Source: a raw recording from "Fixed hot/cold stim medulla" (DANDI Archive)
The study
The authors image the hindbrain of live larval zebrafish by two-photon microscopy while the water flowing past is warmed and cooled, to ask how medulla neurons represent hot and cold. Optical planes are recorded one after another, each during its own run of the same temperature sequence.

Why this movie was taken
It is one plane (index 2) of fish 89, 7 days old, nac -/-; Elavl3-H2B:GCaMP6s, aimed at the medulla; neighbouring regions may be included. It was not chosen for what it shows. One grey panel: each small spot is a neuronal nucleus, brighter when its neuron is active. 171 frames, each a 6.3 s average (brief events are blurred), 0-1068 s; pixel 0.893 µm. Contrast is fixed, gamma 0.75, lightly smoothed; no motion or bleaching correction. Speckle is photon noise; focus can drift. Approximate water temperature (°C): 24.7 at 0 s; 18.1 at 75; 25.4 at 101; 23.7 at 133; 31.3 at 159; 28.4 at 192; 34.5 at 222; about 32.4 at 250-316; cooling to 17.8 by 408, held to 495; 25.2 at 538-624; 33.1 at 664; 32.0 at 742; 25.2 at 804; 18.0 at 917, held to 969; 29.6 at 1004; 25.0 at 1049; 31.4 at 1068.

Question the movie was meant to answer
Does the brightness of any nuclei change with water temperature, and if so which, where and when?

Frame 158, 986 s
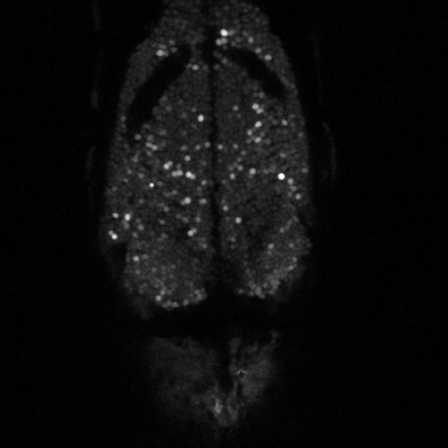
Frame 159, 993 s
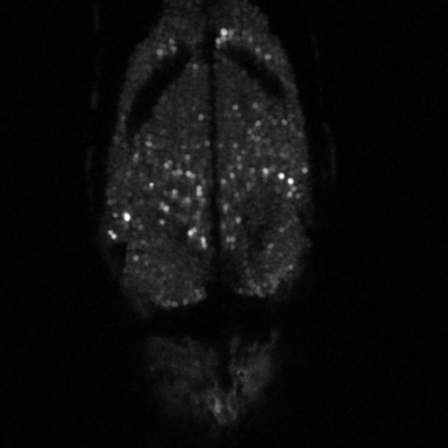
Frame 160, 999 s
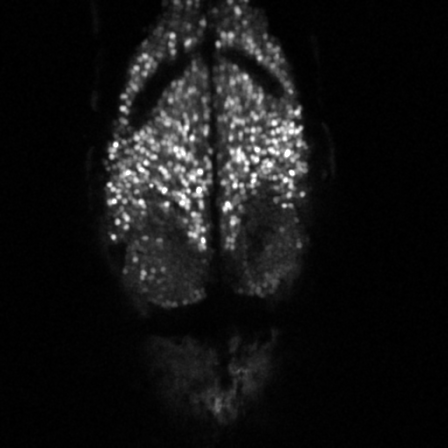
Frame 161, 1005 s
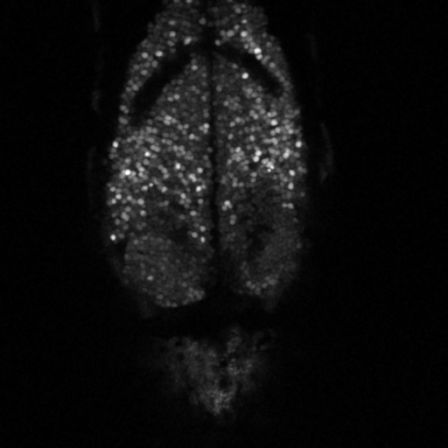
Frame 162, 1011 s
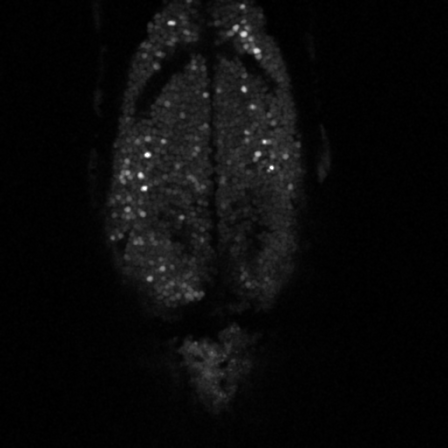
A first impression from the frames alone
One near-synchronous medullary volley on rewarming from 18 °C, absent at other warmings. Seen: at 999 s (about 28 °C) most distinguishable medullary nuclei brighten in one 6 s frame. The granule-like regions beyond a sharp border stay dim, and almost all the extra activity is gone by 1011 s while the water is still near 29 °C. Stretched nuclei at 993-999 s suggest movement. Warming near 100 s, 159 s, 222 s, 521-660 s and 1055-1068 s gave nothing comparable. Earlier notes report bursts at the same stimulus time in three other runs of this fish but not in two other fish. Inference: fast warming after a long cold hold crosses a threshold for escape or struggle, a cold-offset rebound, or a seizure-like state. Since 1005 s differs in depth, part of the fading is sampling.

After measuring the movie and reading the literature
Hindbrain-wide burst during the fastest rewarming, probably a struggle
When the water around one young zebrafish was warmed quickly after a cold spell, many hindbrain nerve cells lit up within the same few seconds in all four recordings opened from that fish, but closely similar bursts also came at four other moments, three of them during cooling, so this looks like a strong body movement often set off by fast rewarming rather than a response to warmth as such.

The tests that would decide the cause cannot be run here: there is no tail, motor-nerve or flow record, and warming rate, step size and cold hold were not varied separately. What follows is a seen pattern with an inferred cause, in one fish.

The observation is real. At 999 s the medulla brightens almost threefold over the frame before, while the rostral granule-like regions stay near baseline. Of nuclei detectable in that frame, 76% of 266 in the medulla exceed 1.5 times their preceding maximum, against 3.4% of 59 in the granule regions and 0.6% of 311 in a quiet control. Choosing nuclei beforehand gives 57-66% in the strongest bands. There are no duplicated frames and saturation is low. The 6.3 s average hides any order within the burst but cannot create it. The depth shift the reader feared is present; in plane 0 depth recovers and the burst is equally gone.

All 4 opened runs of fish 89 show it within about one frame, with a chance of about 2e-5. It is medulla-wide in planes 0 and 2, partial in plane 9 and weak in plane 11, where nucleus counts did not exceed controls. Fish 90 showed none at this step; fish 62 was warmed too slowly to test.

The interpretation needs correcting. Template matching finds 8 such volleys in the 4 runs, and 4 lie elsewhere: 13-19 s in plane 0, and 107, 333-339 and 786-792 s in plane 9, three of them during cooling. Their maps match the rewarming volley (r = 0.90 in plane 0; 0.79-0.92 in plane 9), whereas it correlates -0.13 to 0.11 with cold responses; the volleys at other times reach 0.29. So one stereotyped population event arises in different circumstances.

All 8 volleys have strong front-to-back blur in the same or preceding frame, but 12 of 24 strongly blurred frames have no volley. Movement therefore accompanies the volley and is not sufficient for it. In the non-brightening granule boxes, blur rises at 999 s and not before, so which comes first is unknown. A struggle or escape-like volley is the best reading, at 75%; a seizure is unlikely, with one burst and no afterdischarge.

The main phase of this warming (979-1004 s) is the steepest and largest in the protocol (0.41 °C/s, 10.2 °C), so "absent at other warmings" compares unequal steps.

I found no source paper. The nearest opened paper, PMC12393609, already studies struggles with this indicator and preparation. What is left is a repeatable timing at fast rewarming in one fish.

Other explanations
1. Cold-offset rebound specific to rewarming (about 8%). For: 4 of 4 alignment. Against: 3 of 8 volleys came during cooling (p0 13-19 s, p9 333-339 and 786-792 s); 0 of 4 runs had a template-matching volley during the 495-540 s warming after a longer cold hold, though that was slow, 0.17 °C/s.
2. Seizure-like state (about 5%). For: massive synchrony at this frame time. Against: one 6-13 s burst, no afterdischarge, nothing matching it in the hotter periods of this movie; granule region spared at 999 s. No electrical record.
3. Mechanical jolt or bubble from flow switching (about 12% as trigger). For: would be time-locked; some other volleys fall near stimulus transitions. Against: most transitions give none. Untestable here.
4. Optical, depth, averaging or display artefact (under 2%). Granule regions in the same frame stay flat, saturation is low, no duplicates; 12 blur-only frames show that smearing does not make the pattern.
5. Coincidental spontaneous struggles (about 5%). Against: chance about 2e-5, one fish.

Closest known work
Nearest: PMC12393609 (passages opened): larval zebrafish, Elavl3-H2B-GCaMP6s, two-photon, head-restrained and tail-free, with struggles scored and related to hindbrain activity. Same: indicator, preparation, struggle during imaging. Differs: no thermal stimulus; no single medulla-wide volley in the passages read. Left as new: only the 4 of 4 timing at a fast rewarming step in one fish.
PMC12151342 (passages opened): zebrafish swim initiation depends on temperature and its change; mixed sensory-motor neurons. Differs: swim bouts, no rewarming volley in the passages read.
PMC10624821 (passages opened): Drosophila neurons burst to heating or cooling above 0.2 °C/s and prime escape. Differs: fly, few neurons. Our fish also warmed at 0.25-0.34 °C/s mostly without volleys.
PMC10545542 (passages opened): brainstem stimulation evokes swims or struggle, with distributed reticulospinal recruitment.
PMC6134141 (passages opened): hindbrain imaging in swimming larvae; struggles excluded.
PMC4508848 (passages opened): aversive taste evokes tail flips; another sense.

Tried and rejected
Duplication, saturation or global brightness: rejected. Fading as pure depth shift: rejected in plane 0, unresolved in the main plane.
Rewarming specificity: rejected, 4 of 8 volleys fall elsewhere, 3 during cooling.
Blur as cause of brightening: rejected, 12 of 24 blurred frames have no volley; the same count weakens "every movement recruits it".
"Absent in two other fish": weakened. Fish 62 warmed at only about 0.15 °C/s. Fish 90 is a real negative at this step, and the detector works there (onsets at 220 and 685 s), but one plane cannot establish a fish difference.
Averaging and processing: 15 raw frames per 6.3 s image can merge sequential activity and stretch moving nuclei, so synchrony below 6.3 s, spread and order are untestable. It cannot add the medulla-only brightening. Movie contrast is fixed and clipped, so amplitudes are approximate.
Blur in granule boxes only, meant to separate movement from brightening, gave z 3.0-3.4 at 999 s in p2 and p0, but the frame before was not raised there (0.0, -1.2), so lead of movement is not supported.
Nucleus counts from pre-event frames failed in deep planes: 15% and 9% against controls 13% and 12%.

